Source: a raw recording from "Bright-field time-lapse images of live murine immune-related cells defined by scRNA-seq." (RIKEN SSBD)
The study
Single live mouse cells were filmed in bright field, then isolated with an automated cell picker and profiled by single-cell RNA sequencing, which gave each cell its type. One set covers three cell lines (T cell, leukemia, hematopoietic progenitor); the other covers primary peripheral blood mononuclear cells (CD4+ T, CD8+ T and B cells).

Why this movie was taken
It is one of many in the collection, which pairs each cell's live images with its sequencing-based type; it was not chosen for a particular event. It shows one primary CD4+ T cell. Greyscale transmitted light, Nikon Ti2-E inverted microscope, 20x objective, one focal plane, no fluorescent marker: brightness is optical contrast and depends on focus. 30 frames, 1 min apart, 0 to 29 min. The field is a 32 x 32 µm crop, enlarged 4x from 100 x 100 px (0.08 µm per pixel as shown; original 0.32 µm, so fine detail is interpolated), with fixed contrast and no frames dropped or averaged. The crop appears to be re-centred on the cell in each frame (inferred), so travel cannot be read from position. No treatment, stimulus or control is recorded; medium, temperature and substrate are unknown.

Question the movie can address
What do the cell's outline, size and internal bright-field texture look like over 29 min, and do they change?

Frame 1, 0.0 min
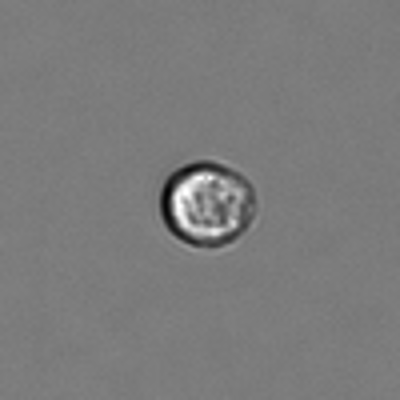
The system is a single primary mouse CD4+ T cell, a helper lymphocyte that normally circulates through blood and lymphoid tissue, scanning antigen-presenting cells with its T-cell receptor. In such cells generally, a large nucleus with patchy, condensed chromatin fills most of the volume, wrapped in a thin cytoplasm holding a few mitochondria and the centrosome. A cortex of actin and myosin under the membrane keeps the cell round in suspension and, when the cell polarises, pushes out a leading edge and contracts the rear. The experiment asks how much of this physical state shows in unlabelled images of a cell later typed by its RNA; here that means following outline, size and texture for 29 min.

At the start the cell is compact and nearly round, about 7 to 8 µm across, a size that fits a small, resting lymphocyte rather than an enlarged blast. Its edge is smooth and continuous, without blebs or a drawn-out tail, so nothing suggests membrane failure. One side bulges slightly, with a weaker rim and greyer interior; this is probably a thinner cytoplasmic cap beside an off-centre nucleus, perhaps early polarity, although tilt or focus could contribute. The mottled interior probably combines chromatin clumps and organelles, which bright field cannot separate.

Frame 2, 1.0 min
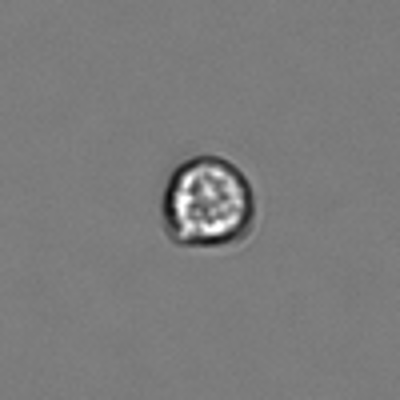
The T cell is reshaping its surface, rolling, or both: within one minute the broad side bulge has gone and that flank has a strong, rounded rim. A small blunt corner now projects about a third of the way round the cell, with a weaker rim and bright interior reaching into it. A faint grey fringe also lies outside the rim on another flank, possibly a thin fold of membrane. Against the faint fixed texture of the background, the cell has meanwhile shifted by nearly 3 µm, so it is not firmly anchored.

In lymphocytes generally, actin assembly and myosin contraction can retract one protrusion and raise another within tens of seconds, so an active cortex is plausible. A loosely attached cell could also turn and present a different side. The internal mottling is rearranged throughout, but this happens within a minute even in another CD4+ T cell of the collection that hardly travels, so it does not by itself show rotation; the new corner is also sharper than the old bulge, so turning within the image plane alone does not explain it. Overall size stays near 7 to 7.5 µm, with no sign of swelling or shrinkage. The asymmetry noted earlier was therefore not a fixed polarity axis in this view.

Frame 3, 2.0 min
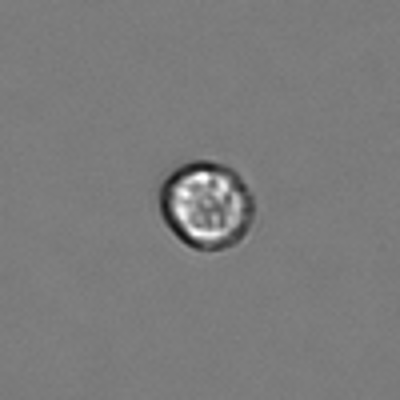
The T cell has taken back the blunt corner and is again lopsided in a gentler way, so its surface features last about a minute or less in this view. Where the corner stood, the edge is now smooth, strong and slightly flattened. On roughly the opposite flank the rim has become broad, grey and uneven, with a pale crescent just inside it. This flank includes the area of the earlier faint fringe, so a thin fold there may have merged with the cell body or turned into view.

One explanation is that cortical actin and myosin withdraw one protrusion while a low, thin cytoplasmic cap forms elsewhere, as unpolarised lymphocytes commonly do. Rolling remains possible, because the cell has again shifted by about 2.6 µm against the background texture and no single granule can be followed at one frame per minute. The rearranged mottling does not decide between them, since organelles and chromatin could also move inside a cell that stays put. The cell stays about 7 to 8 µm across with a continuous outline, so there is no sign of volume loss, blebbing or a settled front and rear.

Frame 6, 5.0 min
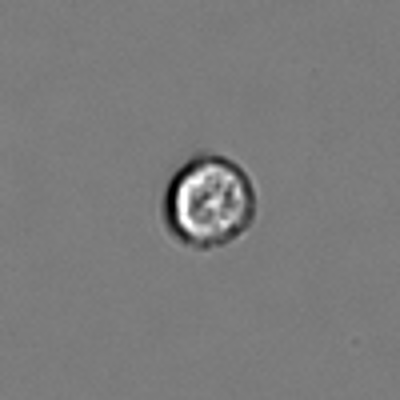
The T cell raises a distinct lobe and loses it again within about two minutes, the largest shape change so far, while it travels about 5 µm per minute against the background texture, roughly twice its earlier pace. It is almost round with an even rim at 3 min. At 4 min a blunt lobe stands roughly 1 µm out from one flank, set off by a shallow notch, and by 5 min the outline is round again.

Lymphocyte cortices can do this either by actin assembly pushing out a pseudopod, or by myosin squeezing cytoplasm through a weakened patch as a bleb, which actin then rebuilds and retracts. The lobe's mottled interior slightly favours a pseudopod, since fresh blebs are usually clear. The notch makes real deformation likelier than before, but a lobe rolling in and out of profile remains possible, especially in a cell that is moving.

The rim beside the lobe was also weak and grey, as on this general side at 2 min, and stays patchy there at 5 min. This could be a repeatedly active flank, but a one-sided weak rim also persists in another CD4+ T cell that hardly travels, so uneven illumination may be enough. The round profile returns to about 7 to 7.5 µm across, without evident volume loss.

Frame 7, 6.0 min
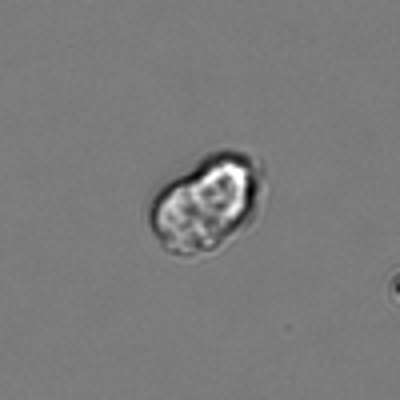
The T cell has changed from a sphere into an elongated, two-part body within one minute. It is now about 10 µm long and 6.5 to 7 µm wide, with a shallow waist on one flank. Rolling alone is unlikely to explain this, since this shape seen end-on should look narrower than the disc at 5 min, so real deformation is now well supported. The dimensions fit a roughly constant volume, though depth is unseen.

One end is compact with a strong rim; the other is broader, greyer and scalloped at its tip. In polarising lymphocytes, actin assembly spreads a front while myosin contracts elsewhere and the nucleus deforms through the constriction. A background speck and the background texture both shifted about 5 µm relative to the cell, so the cell was displaced, and the grey end points sideways and somewhat backward from that path. The compact end also lies more than 50° off the path. The long axis is therefore not simply a crawling axis, and front and rear remain unassigned; a faint fringe beside the compact end could be another thin fold.

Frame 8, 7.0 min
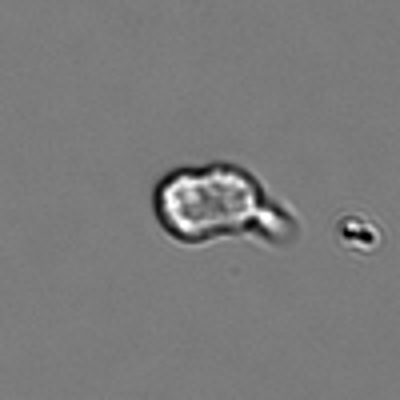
The T cell has pushed out a stalked protrusion, about 3 to 3.5 µm long and joined to the body by a narrow neck. The body stays elongated, about 9 by 6.5 µm, but its grey, scalloped end now has a strong rim, weakening that end's claim to be a front.

The protrusion has clear side walls and a fading tip, so it is probably a rounded process leaving the focal plane rather than a flat sheet. It could be an actin-driven pseudopod, a myosin-driven bleb or a uropod, the contractile rear handle of migrating lymphocytes. The fringe seen nearby at 6 min may have been its out-of-focus precursor.

The faint speck, a larger two-lobed particle and the background texture all shifted by similar amounts relative to the cell, supporting cell displacement of about 7 µm in a minute, roughly in the protrusion's direction. This favours a leading process over a trailing uropod. The speed fits lymphocyte crawling in other settings (T cells in lymph nodes average more than 10 µm/min, PMC4865483), but passive drift remains possible.

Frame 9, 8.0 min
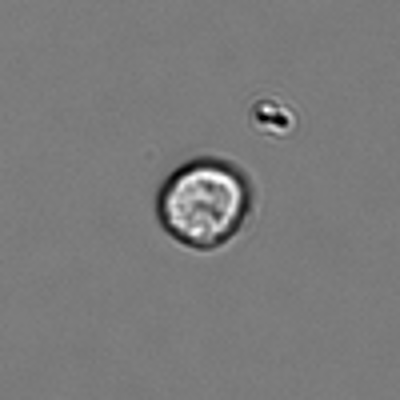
The T cell has abandoned its elongated shape and stalked process within a minute, rounding to about 7.5 µm across with a strong, continuous rim. A 6.5 µm wide body seen end-on would look narrower, so the body itself has rounded. The process was probably withdrawn as cortical actin and myosin tension evened out, although a stub pointing along the viewing axis would be hidden. The rounded volume roughly matches the earlier body plus process, so nothing suggests the process was shed.

The speck and the two-lobed particle keep the same spacing, and the latter its orientation, making independent drift unlikely; they are probably stuck to the substrate. Against them the cell moved about 11 µm, again roughly where the process had pointed. That is compatible with fast lymphocyte crawling and a leading role for the process, but a loosened, round cell could also be carried by flow. Protrusion and rounding may therefore alternate during travel, without lasting polarity.

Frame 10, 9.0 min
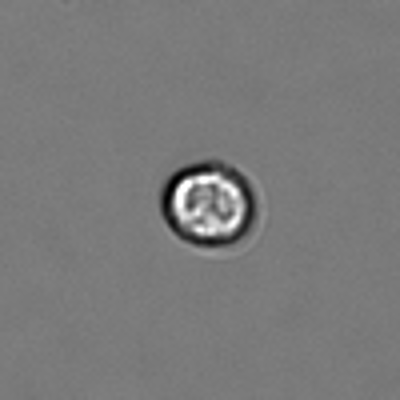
The T cell stays rounded but keeps changing its position and surface, so rounding at 8 min did not mark an arrest; it is the fastest minute so far. Its profile is about 7.5 by 7 µm, with no new lobe or stalk and no convincing volume change. The two-lobed particle has left the cell-centred view and the speck has reached its very margin. Both the speck and the background texture show that the cell moved about 14.5 µm, still in much the same direction. Covering that distance while round at both time points makes rolling or flow more plausible than before, although a brief crawling phase between frames would be missed: a 7.5 µm sphere rolling without slip would turn more than halfway round in that minute, and the process seen at 7 min is not needed for the motion.

A faint arc now lies roughly 1 µm outside one flank, and a short stretch of rim nearby is weak and uneven. This may be a thin actin-supported fold or lamella, but a defocus halo could look similar. The coarser, higher-contrast interior probably reflects rotation or a focus shift rather than chromatin remodelling.

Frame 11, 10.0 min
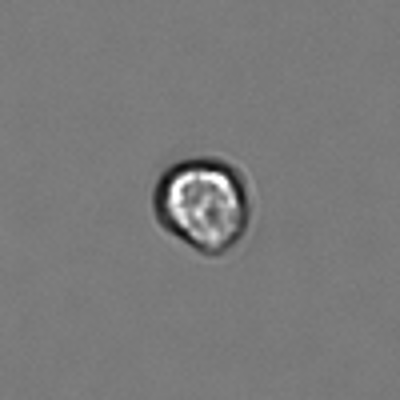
The T cell breaks its symmetry again, drawing one side into a blunt taper without a neck, while moving as fast as in the previous minute (about 14.5 µm against the background texture). Its outline goes from about 7.5 by 7 µm to a teardrop roughly 8 µm long, with a rounded, strong-rimmed end and a straightened flank leading to a weaker-rimmed tip. The tip faces roughly forward along the path, so cortical actin is more likely pushing cytoplasm ahead here than myosin squeezing a rear; one frame cannot settle it. Mottled contents reach close to the tip, which fits a broad pseudopod better than a clear, fresh bleb. A turn exposing an existing bulge remains possible in a cell that may be rolling.

The pale fringe now follows most of the outline, including the tip, so the arc at 9 min was more likely a defocus halo than a membrane fold. The modest increase in profile does not establish swelling, as depth is unseen. The cell was already moving at this pace while round, so the taper is not what drives the motion.

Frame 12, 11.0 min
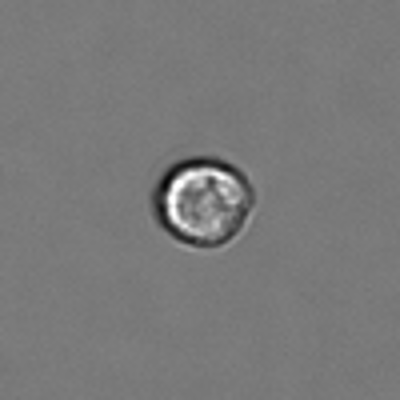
The T cell has withdrawn its blunt taper and rounded up again within a minute, so this asymmetry was also short-lived. The former tip is now a smooth curve. A much smaller corner, standing out by roughly 0.5 µm, interrupts the outline about a quarter turn away. Turning within the image plane could move the tip there but not shrink it, so the cortex probably pulled most of the taper back, unless the taper tilted toward the viewing axis.

The rim is weak and grey at the corner and mottled along the flank between it and the old tip. A pale patch beside the corner, set off by a dark band, may be a cytoplasmic pocket next to the nucleus, but bright field cannot identify it. The profile is about 8 by 7.4 µm, with no clear volume change or blebbing. Against the background texture the cell moved about 11 µm, slower than before but in the same general direction, so losing the forward taper did not stop or turn it; repeated, brief deformation still fits an active cortex without stable polarity.

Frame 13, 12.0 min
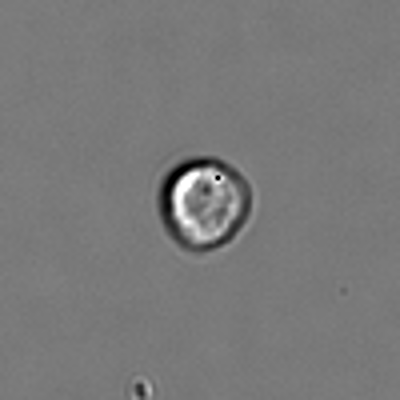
The T cell has smoothed away the small corner and settled into a rounded, slightly angular profile of about 7.5 by 7.5 µm. A broad shoulder with a wide, grey rim now occupies that flank, while the opposite rim is thick and sharply contrasted. Cortical tension has probably absorbed the corner into a low cytoplasmic bulge, although a tilt could produce the same unevenness. Nothing indicates blebbing or volume loss.

A soft dark spot inside the cell lies close to one seen at 11 min and may be the same granule or chromatin clump, which would limit how far the cell turned. The tiny, jet-black dot beside it is too sharp for an organelle and is probably a pixel artefact, so it should not be read as a new granule.

A speck and a particle have entered the cell-centred view. The background texture shows that the cell moved about 8.5 µm this minute in its earlier direction, so displacement while nearly round continues, by crawling or by drift.

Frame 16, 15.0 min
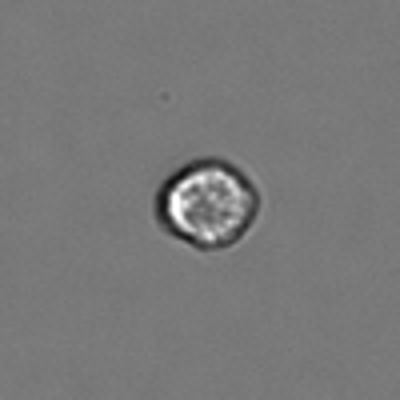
The T cell is travelling while repeatedly reshaping its cortex. The particle and speck shift together with the background texture, keeping their spacing, so they are probably stuck to the substrate. Against them the cell moved about 5 µm, then 10 µm, then 7 µm in successive minutes, veering gradually one way. That speed is within reach of lymphocyte crawling, but so straight a path is also what flow would give, and no strong elongation accompanies the fastest step.

A small corner forms at 13 min on a side flank, roughly at right angles to the path, and is absorbed by 14 min, when a blunt, grey-rimmed corner faces roughly forward. By 15 min this forward corner persists, and the outline has become a blunt lemon of about 8.4 by 7.5 µm, with a shallow dent beside its broad trailing end. Actin may be pushing the forward side while myosin squeezes the rear. The weak rim has stayed on this side since 12 min, but it has lain on much the same side in most frames since the start, and a CD4+ T cell in the collection that does not travel also keeps a weak rim on one side. Uneven illumination could therefore explain it, and it is not good evidence for stable polarity or against rolling. Nothing suggests blebbing or volume loss.

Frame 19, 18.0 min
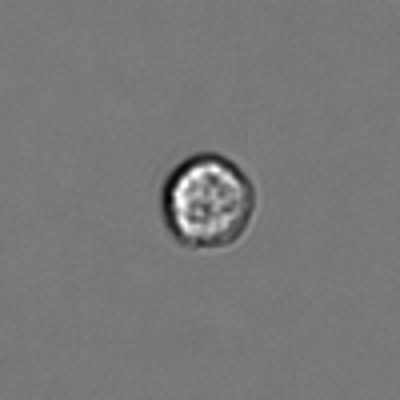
The T cell keeps moving while its cortex changes form each minute, so the forward corner at 15 min was not a lasting leading edge. By 16 min the cell had lost that corner and raised a sharper, roughly 0.5 µm point on a rear-side flank. By 17 min that point is gone and a shallow dent sets off a small lobe farther round. By 18 min the cell is rounded again, about 7.4 by 7.8 µm. Against the background it moved about 6, 6 and 4.5 µm in these minutes, always in the same general direction, so the path stays steady while the shape does not.

Local myosin contraction probably makes the dents while actin rebuilds the bulges, although tilt could hide or expose some of them. The greyer rim shifts between minutes but now spans a broad part of the forward half. A low cytoplasmic cap would look like this, but the rim is weak on this side in most frames, so uneven illumination is as likely as a front-rear bias. Nothing suggests volume loss or sustained blebbing.

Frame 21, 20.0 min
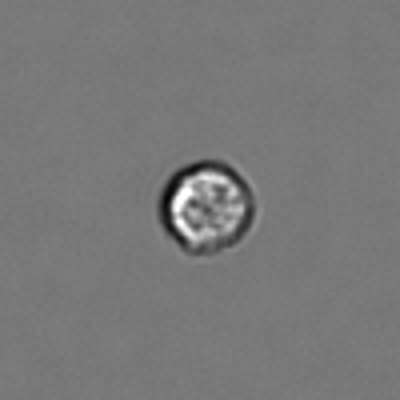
The T cell withdraws or turns away its broad forward cap, then raises a small, local bulge, so no leading edge has settled since 18 min. By 19 min the cell is almost round with a strong rim nearly all the way round, only slightly greyer on one side. By 20 min a low lobe about 3 µm wide, with a soft grey rim, stands out by roughly 0.5 µm there, near one margin of the former cap, and shallow dents set it off.

Actin assembly may be pushing a blunt pseudopod, or cortical tension may be forcing cytoplasm through a softer patch; tilt could also bring a bulge into profile. The opposite rim stays thick and dark, perhaps from lasting asymmetry, but uneven illumination could do the same.

The bright ring around a mottled core at 19 min probably reflects focus or rotation, not chromatin remodelling. The profile stays near 7.5 µm, without evident volume loss. Against the background texture the cell moved about 9.5 µm while becoming rounder, then 6 µm as the lobe appeared, along its earlier path; its faster step again comes without elongation.

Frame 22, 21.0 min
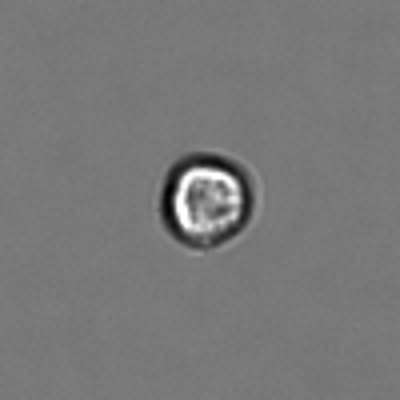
The T cell has taken its low lobe back within a minute, so this was another brief protrusion rather than the start of a leading edge. The shallow dents have gone and the flank is now a smooth, blunt taper. The rim is still weakest there, with a small pale gap that may be the last remnant of the lobe. The weak spot staying on the same side fits retraction in place, probably by actin rebuilding and myosin contraction under the membrane, though a tilt could also hide the bulge, and the rim tends to be weak on this general side anyway.

The rim and the bright ring inside it have thickened, much as at 19 min. The cell may have drawn up into a taller, more spherical shape that bends light more strongly, but a focus shift would look the same, so the smaller-looking mottled core is not evidence of nuclear shrinkage. The profile stays about 7.4 by 7.8 µm, without evident volume loss. The cell moved about 6 µm against the background texture, on much the same course, so retracting the lobe did not change its travel.

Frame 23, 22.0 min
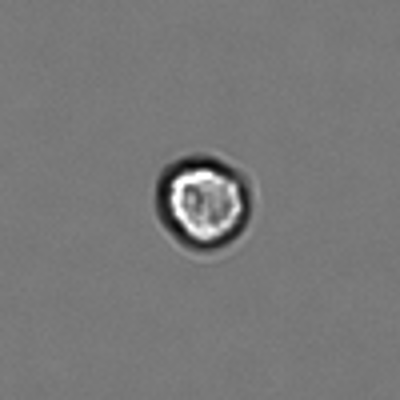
The T cell has finished absorbing the lobe raised at 20 min. The pale gap has closed, and that flank now has a smooth, strong rim, so the weak patch there at 21 min was a temporary state of the surface, not a permanent thin spot. Cortical actin and myosin have probably evened out along this side, although a slight tilt could also have carried the patch out of profile.

The cell is not perfectly round: one side flank has straightened, and the rim across from it has a soft, grey shoulder beside a very shallow dent. That may be the next low cytoplasmic bulge, but it is too slight to call a protrusion. The mottling is rearranged, with a pale spot about 0.5 to 1 µm wide bordered by a dark band; chromatin, a vesicle or overlapping organelles could all look like this. The profile is about 7.7 by 7.5 µm, without evident volume loss or blebbing. Travel has slowed to about 3 µm in this minute, half the previous step.

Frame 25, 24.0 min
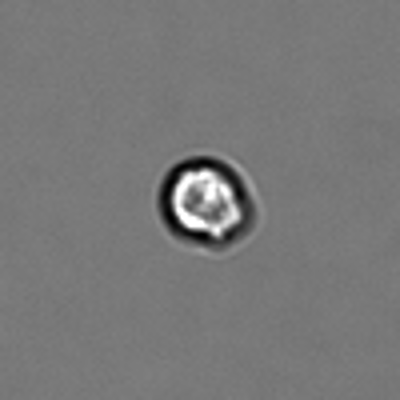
The T cell replaces one small bulge with another and then builds a broader cap, so its cortex is still changing the site of activity from minute to minute. The soft shoulder of 22 min never became a protrusion: by 23 min that flank is smooth, while a small grey corner beside a shallow dent stands out on roughly the opposite side. By 24 min that corner has gone, and a wide, blunt cap with a weak rim occupies a flank about a third of the way round, with a dent at one margin and a flattened side at the other.

Cytoplasm has probably been pushed into the cap by local actin assembly or by contraction elsewhere. The cap is broader than the corner, so in-plane turning alone cannot explain it, although a tilt could. A bright peg reaching into the rim beside the dent may be a surface fold or an organelle. The profile is about 8 by 7.5 µm, without evident volume loss. The cell moves slowly, about 4.5 then 3.5 µm per minute against the background texture, with the cap roughly on its forward side.

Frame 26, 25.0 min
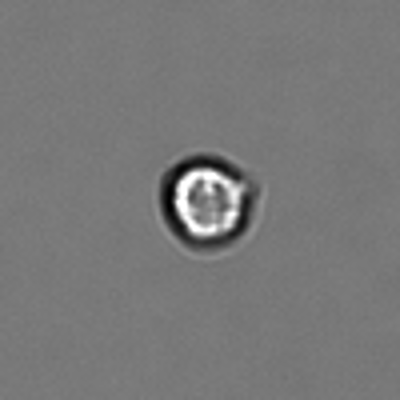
The T cell has taken back most of its broad cap within a minute and, for the first time, has turned back on its path. Against the background texture it moved about 3 µm in a direction well over 90° from its previous course, so the cap of 24 min did not go on to lead it forward. A small point is left, or newly raised, near one margin of where the cap stood. The rest of that flank is now smooth, with a strong rim, and the dent beside it has filled. The point stands out by only about 0.5 µm; a pale channel interrupts the rim at its base and its tip is grey, so it is probably a narrow ruffle or short process seen partly out of focus.

Cortical contraction probably pulled the cap in while actin held or rebuilt this one spot. The bright peg of 24 min could instead have turned about 90° to become the channel, but a pale patch between two dark areas inside the cell stays in nearly the same place, which weakly argues against so large a turn. The body is about 7.5 by 7.8 µm, without evident volume loss. Still no front has stabilised; a step back could be active wandering or a lull in whatever carried the cell.

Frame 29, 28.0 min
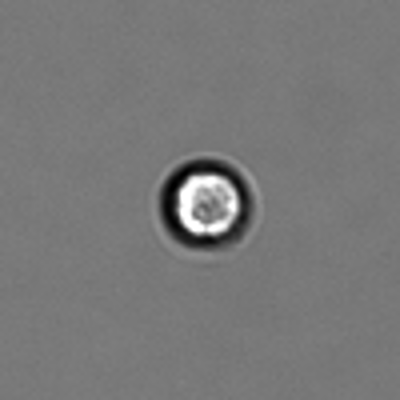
The T cell almost stops travelling and then sets off again, while its small point gives way to a low, broad cap that is withdrawn, leaving one of the roundest profiles so far. It moved about 2 µm by 26 min and under 1 µm by 27 min against the background texture, its slowest minutes, then nearly 6 µm by 28 min in its earlier direction. At 26 min a faint crescent about 3 to 4 µm wide lies outside a still-strong rim on the flank that held the point. Its lack of mottling suggests a thin actin-supported lamella or a shallow, organelle-free bleb rather than a pseudopod filled with granular cytoplasm; a tilted fold could look similar. That it forms in a cell that is hardly moving shows the cortex can change shape without travel.

By 27 min the crescent has gone and the outline is slightly angular, with a ragged rim on the opposite flank, perhaps small ruffles. By 28 min these too are smoothed out, probably as cortical tension evens out. The rim and inner bright ring thicken and the outer fringe widens, so the cell may be taller or simply at another focus; its mottled core need not have shrunk. The final profile is about 7.2 to 7.5 µm, without clear volume loss. Travel resumes just as the outline becomes roundest, so it needs no visible front.

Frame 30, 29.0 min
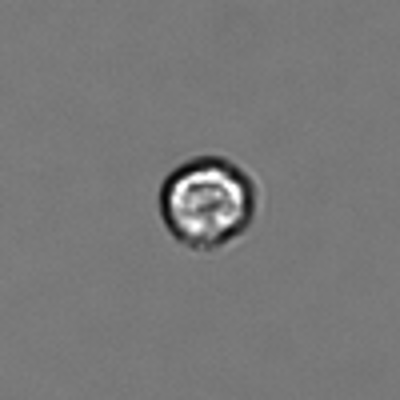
The T cell breaks its round outline once more while picking up speed, moving about 9.5 µm in this minute along its usual course. It raises a small, ragged point about 1.5 µm wide where the rim turns grey and broken, with a tiny pale spot in it. A grey channel joins this spot to the interior, and the flank beside it has straightened. Actin is probably pushing out a small ruffle or short process, although a surface fold could look similar; the point sits off to one side of the path. A fine line crossed the inner bright ring at this same place at 28 min, so the site may already have been active, and the smoothness noted then may partly have been defocus.

The rim and outer fringe thin and the mottled core looks larger again, with no change in profile (about 7.5 by 7.6 µm), supporting a focus or height effect rather than nuclear change. The movie thus ends with a cell of steady size, apparently intact, still reshaping its cortex and still being displaced, without a lasting front.

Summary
The CD4+ T cell behaves as a small, apparently intact lymphocyte whose surface keeps changing around a nearly constant body. In lymphocytes generally, actin assembly pushes out protrusions while myosin contraction retracts them and rounds the cell; that balance probably operates here, although neither protein is labelled. From 0 to 5 min the cell was about 7 to 8 µm across and raised brief bulges, including a lobe at 4 min. At 6 min it elongated to about 10 µm, at 7 min it carried a stalked process 3 to 3.5 µm long, and by 8 min it was round again. Afterwards only low corners, tapers and caps formed (10, 15, 20, 24 and 26 min), most fading within one to two minutes. Against the background's faint fixed texture, which moves with the stuck particles, the cell was displaced almost throughout: about 3 µm per minute at first, nearly 15 µm per minute at 8 to 10 min, almost still at 25 to 27 min after a brief step back, then 6 to 9.5 µm per minute. It ended about 170 µm from its start along a path of about 185 µm. It finished round with a small, ragged point. No lasting front formed.

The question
The movie answers this partly. Outline clearly changes: the round profile at 0 min and the elongated body with its stalk at 7 min cannot be the same rigid cell turned around, and the cell is round again by 8 min and through most later frames. Size is nearly steady: rounded profiles stay about 7 to 8 µm across, with no evident net swelling or shrinkage from 0 to 29 min, but depth, and so volume, is unmeasured. Texture stays mottled and changes from frame to frame (compare 0, 12, 21 and 29 min); after one minute it is generally no more alike than after ten. The cause is not resolved, because rotation, focus, nuclear movement and organelle movement all look alike, and another CD4+ T cell that stayed in place also changed its mottling. One cell cannot show which features mark CD4+ identity.

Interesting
1. The cell made one large elongated shape, at 6 to 7 min, then rounded. This could be a failed attempt at stable polarity, or a brief crawling step; the long axis at 6 min lay well off the path, while the process at 7 min pointed roughly along it. The deformation is near certain; its cause is uncertain. Filming F-actin and myosin every few seconds in three dimensions, with and without inhibitors, would test this.

2. The cell travelled fastest while round or only slightly tapered (8 to 11 min), and on a nearly straight line. On flat surfaces, motile lymphocytes usually elongate with a front and rear and depend on adhesion (PMC4865483), and modelling suggests that shape changes without adhesion are too slow to explain fast travel (PMC12994749). Of five other cells checked in the collection, three (two CD4+ T, one B) also ran nearly straight, and these and a less directed CD8+ T cell ended displaced toward the same half of the image; one CD4+ T cell stayed put. Being carried by flow, perhaps rolling, is therefore favoured, with a shared guidance cue or active crawling still possible. Displacement is fairly sure; active motility is not. Fixed cells or beads as passive controls, and traction or adhesion imaging, would separate these.

3. The rim was weaker on much the same side in most frames, roughly the side facing the direction of travel. This looks like polarity, but a CD4+ T cell that did not travel also kept its weak rim on one side, so uneven illumination is a sufficient explanation. Rotating the dish, or labelling membrane, centrosome and nucleus, would show whether any of the asymmetry belongs to the cell.

